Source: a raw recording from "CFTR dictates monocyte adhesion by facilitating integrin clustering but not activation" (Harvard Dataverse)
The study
The authors ask how CFTR, the chloride channel mutated in cystic fibrosis, affects monocyte adhesion and the integrins that mediate it. This part of the dataset holds flow-chamber recordings from three experiment days, with or without the chemokine CCL2 and with 0, 10 or 50 µM CFTR inhibitor.

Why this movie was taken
It is one of many fields collected to compare monocyte behaviour under flow between these conditions. This one has CCL2 and no inhibitor (15 September 2022). 'Adherence' names the assay, not the behaviour of each cell. The paper describes a chamber coated with P-selectin and ICAM-1. Monocyte source is not recorded here (other folders use human blood monocytes). Single transmitted-light view with DIC-like relief; no fluorescence, so integrins cannot be seen. The dark band at the top appears to be the channel wall. Flow runs right to left (inferred). 512 x 512 px, about 0.97 µm per pixel (inferred); 30 raw frames, 0.1 s apart (inferred), 0 to 2.9 s. Nothing is recorded as added during the movie. Shear stress and time since perfusion began are unknown; cell density differs between fields. Fixed contrast, no registration or shading correction.

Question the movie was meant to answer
How do monocytes behave on the coated surface under flow with CCL2 and without CFTR inhibitor, and how many, if any, stay in place over about 3 s?

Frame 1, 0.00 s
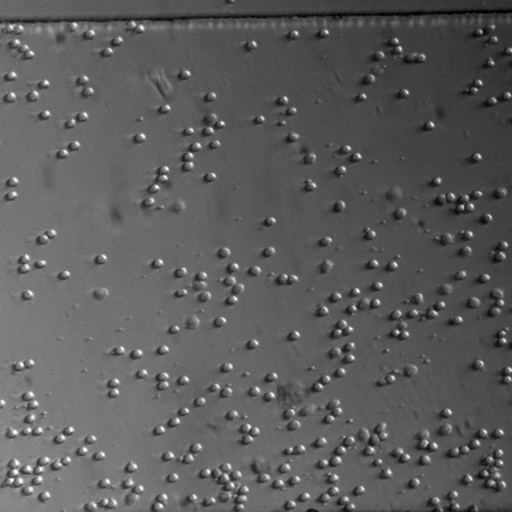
Monocytes here face a stripped-down vessel wall: a flow-chamber floor reportedly coated with P-selectin and ICAM-1. In other work, PSGL-1 on the monocyte forms fast, short-lived bonds with P-selectin, letting the cell tether and roll. CCL2, acting through CCR2, can then switch β2 integrins such as LFA-1 to a high-affinity state that grips ICAM-1 and stops the cell against the drag of flow. CFTR is uninhibited, so this field provides the CCL2 reference for asking whether the channel influences that step. Over about 3 s, displacement should separate passing, rolling and held cells; integrin state itself cannot be seen.

A few hundred cells already lie at or near the surface, so accumulation began before filming. Most are compact and round, roughly 10 µm across, with little sign of the spreading that can follow firm arrest. A minority look broader and lower in relief; these may be flattening, damaged or slightly out of focus. Cells are denser away from the visible wall, with pairs, clusters and oblique strings. Flowing cells captured by earlier arrivals could build such groups, though uneven coating or chance could too. The tiny particles are probably platelets or debris. One frame cannot tell rolling from arrest.

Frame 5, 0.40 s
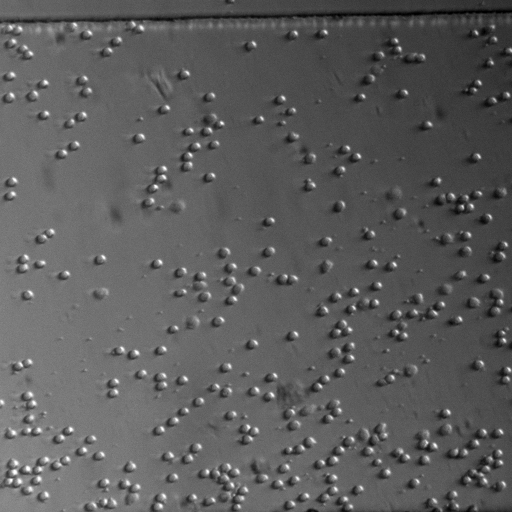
Many of the compact monocytes are slowly translocating along the coated surface, so the crowd is neither free-flowing nor fully arrested. Over 0.4 s most of the movers shift downstream by only about 0.5 to 1.5 µm, roughly 1 to 4 µm/s, while many others barely move. Fixed surface marks hold still, which rules out stage drift. In other work, this slow progress reflects rolling: P-selectin–PSGL-1 bonds break at the upstream edge as new ones form downstream, perhaps with partly activated integrins adding resistance. Rotation is not resolved here, so rolling is inferred.

A few cells already slip. In the dense upstream cluster one monocyte turns pale at 0.10 s and is compact again by 0.20 s, about 7 µm downstream against a neighbour, probably released and caught again. Another in the crowded half travels about a cell diameter, near 30 µm/s, and closes on a downstream pair; it probably has few bonds holding it. By contrast, the broad, low-relief cells stay put. That favours firm attachment, perhaps with flattening through β2 integrin–ICAM-1 bonds, though damaged cells could also stick. Several compact cells also stay in place, but 0.4 s is too short to separate arrest from a pause or very slow rolling.

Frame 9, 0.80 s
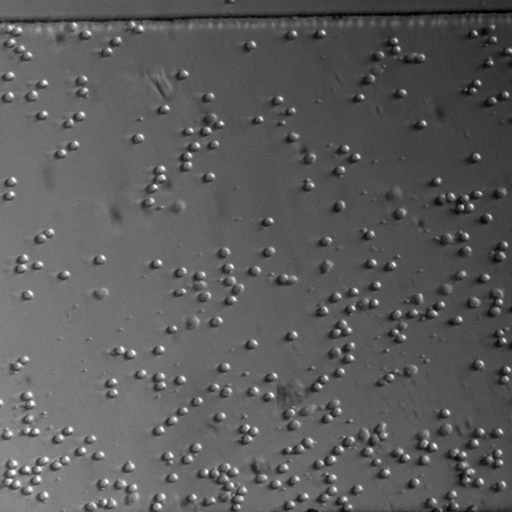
Slow rolling still dominates the moving population, but some monocytes advance by abrupt slips. Many compact cells again creep only about 0.5 to 1.5 µm downstream in 0.4 s. A lone cell on the wall side of the upstream half covers about 5 µm (near 13 µm/s), staying sharp as it goes, which suggests it travels close to the surface on a few short-lived P-selectin bonds. A cell in the crowded half behaves differently: it creeps until 0.50 s, turns pale at 0.60 s, and by 0.70 s is compact again about 8 µm downstream, where it nearly stops. Its last bonds probably failed together and new ones caught it within about 0.1 s. Differences in PSGL-1, integrin activation or local coating could explain the spread.

The broad, low-relief cells have now kept their place for 0.8 s, as have many compact ones, so holding does not require visible spreading. High-affinity β2 integrins gripping ICAM-1 would fit, but very slow rolling is not excluded.

In a dense upstream cluster, at least one cell shifts across the flow as well as along it, probably deflected around held neighbours. Crowding can therefore redirect rolling cells, though individual tracks are ambiguous there.

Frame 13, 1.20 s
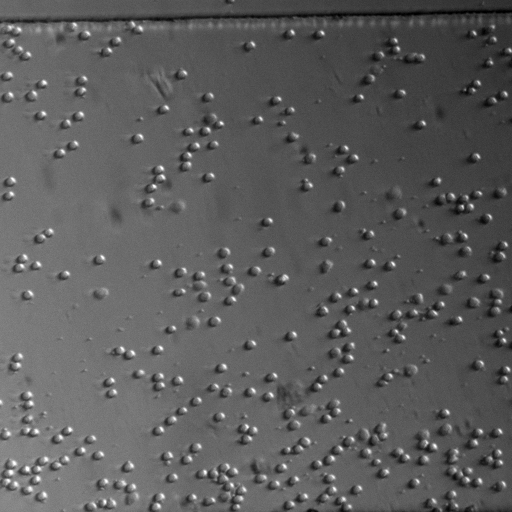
Moving monocytes are now running into slower neighbours, so cell-to-cell collisions shape this population along with bonds to the coating. In a pair near mid-channel, the upstream partner, pale at 0.80 s, disappears as a separate cell by 0.90 s, and the two then overlap as one brighter, uneven object. The upstream cell probably released and was carried onto its partner, which itself barely moved; detachment out of focus is less likely but possible.

In a dense upstream cluster near the edge of the field away from the wall, one cell holds until 1.00 s, blurs at 1.10 s and by 1.20 s has advanced about 8 µm to tuck against a downstream neighbour. At roughly 40 µm/s or more this is a slip stopped by contact rather than steady rolling. Another cell slips obliquely past. Contacts like these could help build the pairs and strings, although lasting cell-to-cell adhesion is not shown.

Most other compact monocytes creep about 0 to 2 µm, and the broad ones remain in place. A held group thus persists beyond 1 s, consistent with integrin-mediated arrest but still not distinguishable from very slow rolling.

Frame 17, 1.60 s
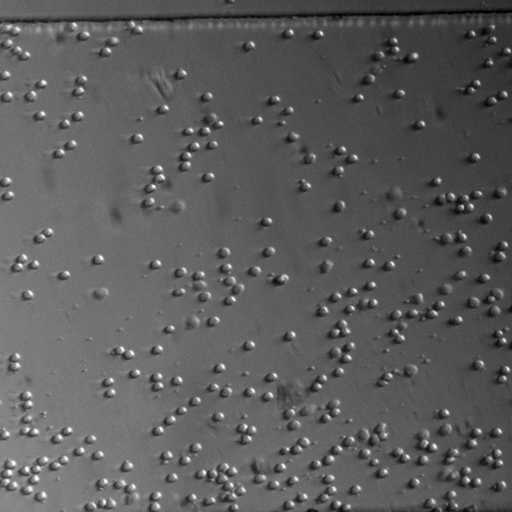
Rolling monocytes keep catching up with slower ones, and contact seems to hold some of them up rather than only deflecting them. Near the channel wall, a compact cell is carried about 8 µm in the last 0.1 s onto its paler downstream partner, leaving one compact profile. That sudden step suggests its remaining bonds failed together. The pair that merged earlier near mid-channel stays overlapped, so such contacts can last at least 0.4 s, although cell-to-cell adhesion is not proven.

At the upstream edge, a small compact monocyte slips obliquely about 6 µm against a broad, low-relief cell, mostly within 0.2 s, then stalls. The broad cell barely moves, so it probably acts as an obstacle; new bonds to the coating could also explain the stop.

Elsewhere, a few lone cells advance about 5 µm (near 12 µm/s), while most move only 0 to 2 µm. The held group now persists to 1.6 s, which favours integrin-supported arrest without excluding very slow rolling.

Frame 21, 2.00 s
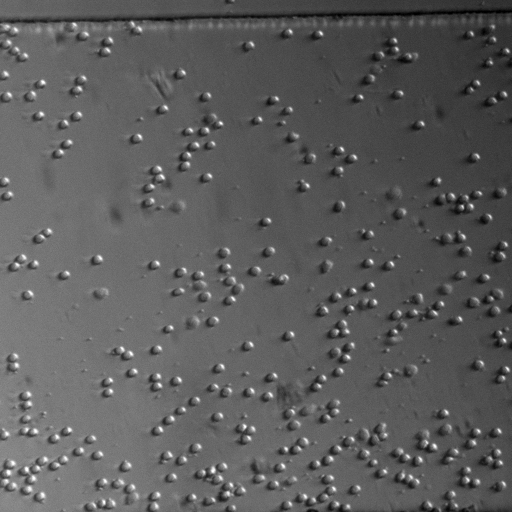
Attachment is proving abruptly reversible for some monocytes, which let go in one step instead of speeding up gradually. In a small cluster in the upstream half, one compact cell moves only about 1 µm until 1.90 s, then by 2.00 s has become a pale smear about 7 µm downstream. Its last bonds probably failed together, with blur from motion, lifting off, or both.

In the dense upstream area away from the wall, two neighbouring compact cells that look pale and displaced together at 1.60 s leave their cluster. They blur into streaks at 1.80 s, and by 1.90 s two extra cells lie about 40 µm away beside a slower cell, one compact and one still smeared; both are settled there by 2.00 s. This probably shows joint release and rapid recapture, with peak speeds near 200 to 300 µm/s, though identity across the gap is uncertain. Stopping beside an existing cell suggests that contact helped to catch them.

The compact cell of the wall-side pair re-emerges on the downstream side of its paler partner, still touching it, while the partner stays put. It has therefore probably passed over or around an attached neighbour, delayed rather than stopped. Most others still creep or hold to 2.0 s.

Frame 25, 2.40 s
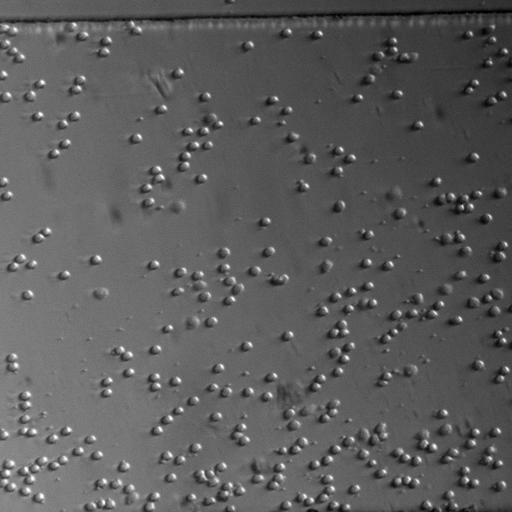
Recapture after release is now clearer: the monocyte that had become a pale smear at 2.00 s is compact again by 2.10 s, about 5 µm farther downstream beside a neighbour. It then creeps only about 2 µm by 2.40 s, so new bonds probably caught it within roughly 0.1 s. Its earlier release was therefore a brief slip, not a loss to the stream.

A second slip follows in a three-cell cluster in the crowded half. Its upstream member holds until 2.20 s, turns pale at 2.30 s and, by 2.40 s, lies about 12 µm downstream on the other side of its barely displaced partners. The paling suggests it rode partly over them, out of focus, before touching down again, though squeezing between them is possible.

Elsewhere, a few compact cells advance about 4 to 5 µm (near 10 to 12 µm/s), while most creep 0 to 2 µm. Many still hold at 2.4 s, consistent with integrin-supported arrest.

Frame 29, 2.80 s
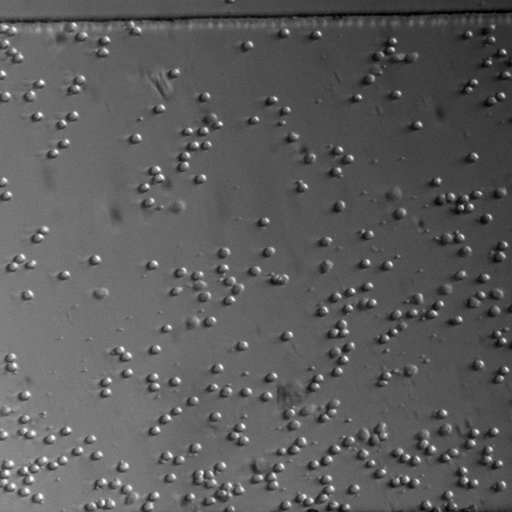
Bond failure can be stepwise, with a brief catch in between, as one monocyte shows in a column near the downstream edge of the field. It holds until 2.50 s, turns pale and moves about 4 µm by 2.60 s, sharpens again at 2.70 s after a similar step, then is pale once more about 12 µm farther on by 2.80 s. New bonds probably slowed it and then failed. Its neighbours above and below barely move, so its own attachments gave way rather than the local flow surging. Whether it is recaptured is not shown.

The compact cell of the wall-side pair creeps about 2 µm until 2.70 s, then turns pale at 2.80 s as it slips about 4 µm farther from its stationary partner. Having parted, the two show delay rather than lasting cell-to-cell adhesion. A fresh compact cell has entered at the upstream edge, so the population is still being fed.

Most monocytes shift only 0 to 2 µm. Many now stay in place to 2.8 s beside slow rollers and a slipping minority, which fits β2 integrin-supported arrest with CFTR uninhibited, although very slow rolling remains possible and this field alone cannot show CFTR's contribution.

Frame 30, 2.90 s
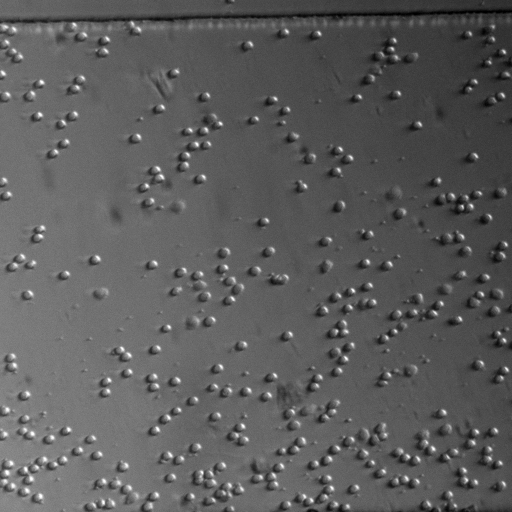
The slipping monocyte near the downstream edge has been caught again: it was pale at 2.80 s and by 2.90 s is compact and sharp, with almost no further advance. This settles the earlier uncertainty about its fate, at least for now: new bonds probably formed within 0.1 s, ending a catch, release and recapture sequence. The cell that left the wall-side pair follows the same course. Pale at 2.80 s, it is compact by 2.90 s about 4 µm downstream, now against a small group of slower cells, so it has left one partner and been stopped beside others.

Release also continues. In a pair toward the downstream edge, the upstream partner slides about 3 µm and comes alongside its nearly stationary companion.

Nearly all other monocytes move less than about 1 µm in this last 0.1 s. Over the whole 2.9 s about three in ten of the cells followed have kept their place to within 1.5 µm. With CCL2 and CFTR uninhibited, the field mixes holding, slow rolling and brief slips often ended by recapture. β2 integrin-supported arrest probably underlies the holding, but about 3 s cannot establish its permanence.

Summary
The coated floor, reportedly P-selectin and ICAM-1, supports a mixed monocyte population in which bond turnover competes with drag. In other work, P-selectin–PSGL-1 bonds support rolling, and CCL2 acting through CCR2 activates and clusters β2 integrins that grip ICAM-1 (PMC13685610). Neither is visible here.

Roughly 280 cells can be followed from 0.00 s. Most creep downstream: the cells that moved at least 2 µm travel a median of about 6.5 µm (middle half 4.5 to 9 µm, or 1.5 to 3 µm/s), so about a third of the cells that seemed still over 0.4 s were rolling slowly. Others, both broad and compact, barely move through 2.90 s. Abrupt slips occur throughout: cells pale, jump several micrometres and become compact again at 0.10 to 0.20 s, 0.60 to 0.70 s, 2.00 to 2.10 s and 2.80 to 2.90 s. From 0.90 s onward moving cells run onto slower neighbours, which delay or deflect them. Between 1.60 and 2.00 s two cells probably leave a cluster together and are stopped about 40 µm downstream beside another cell.

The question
The movie answers partly. With CCL2 and no inhibitor, monocytes roll slowly, hold in place, or slip briefly, often with recapture. About 85 of 278 cells, three in ten, move less than 1.5 µm over the movie. About half of the cells in the most upstream quarter of the field hold, but only a tenth in the most downstream quarter. Two vehicle fields from the same day hold fewer, roughly 5 to 15%, and carry far fewer cells. That agrees with CCL2 supporting arrest, but two other CCL2 fields hold about 15% and 60%, so one field cannot represent the condition. Integrin-supported arrest is likely for the held cells, but dead or nonspecifically stuck cells and very slow rolling remain possible. CFTR's effect requires the inhibitor fields; in other work CFTR-deficient monocytes show defective integrin clustering rather than activation (PMC13685610).

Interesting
1. Some monocytes release abruptly, pale, then become compact again within about 0.1 to 0.2 s. This could mean few load-bearing bonds with fast rebinding. Neutrophils rolling on P-selectin make similar forward microjumps when a single membrane tether breaks (PMC4928115), but tethers are not resolved here. I am confident of the slips, but not of their mechanism. Faster footprint imaging with P-selectin or β2-integrin blockade would test it.

2. Nearly every clearly broad, low-relief cell holds, whereas most compact cells creep, and held cells concentrate upstream. Early spreading, a monocyte subset, damage, or uneven coating could explain this. I am confident of the tendency but not of its cause. Subset and viability labels, plus fluorescent coating maps, would help.

3. Contact affects neighbours differently: the mid-channel pair that overlapped by 0.90 s remains together at 2.90 s, whereas the wall-side cell passes its partner, leaves it and stops beside other cells. Some contacts may involve cell-to-cell adhesion, such as PSGL-1 binding leukocyte L-selectin, and others only obstruction. Confidence in adhesion is low. L-selectin blockade and a range of cell densities could separate these.

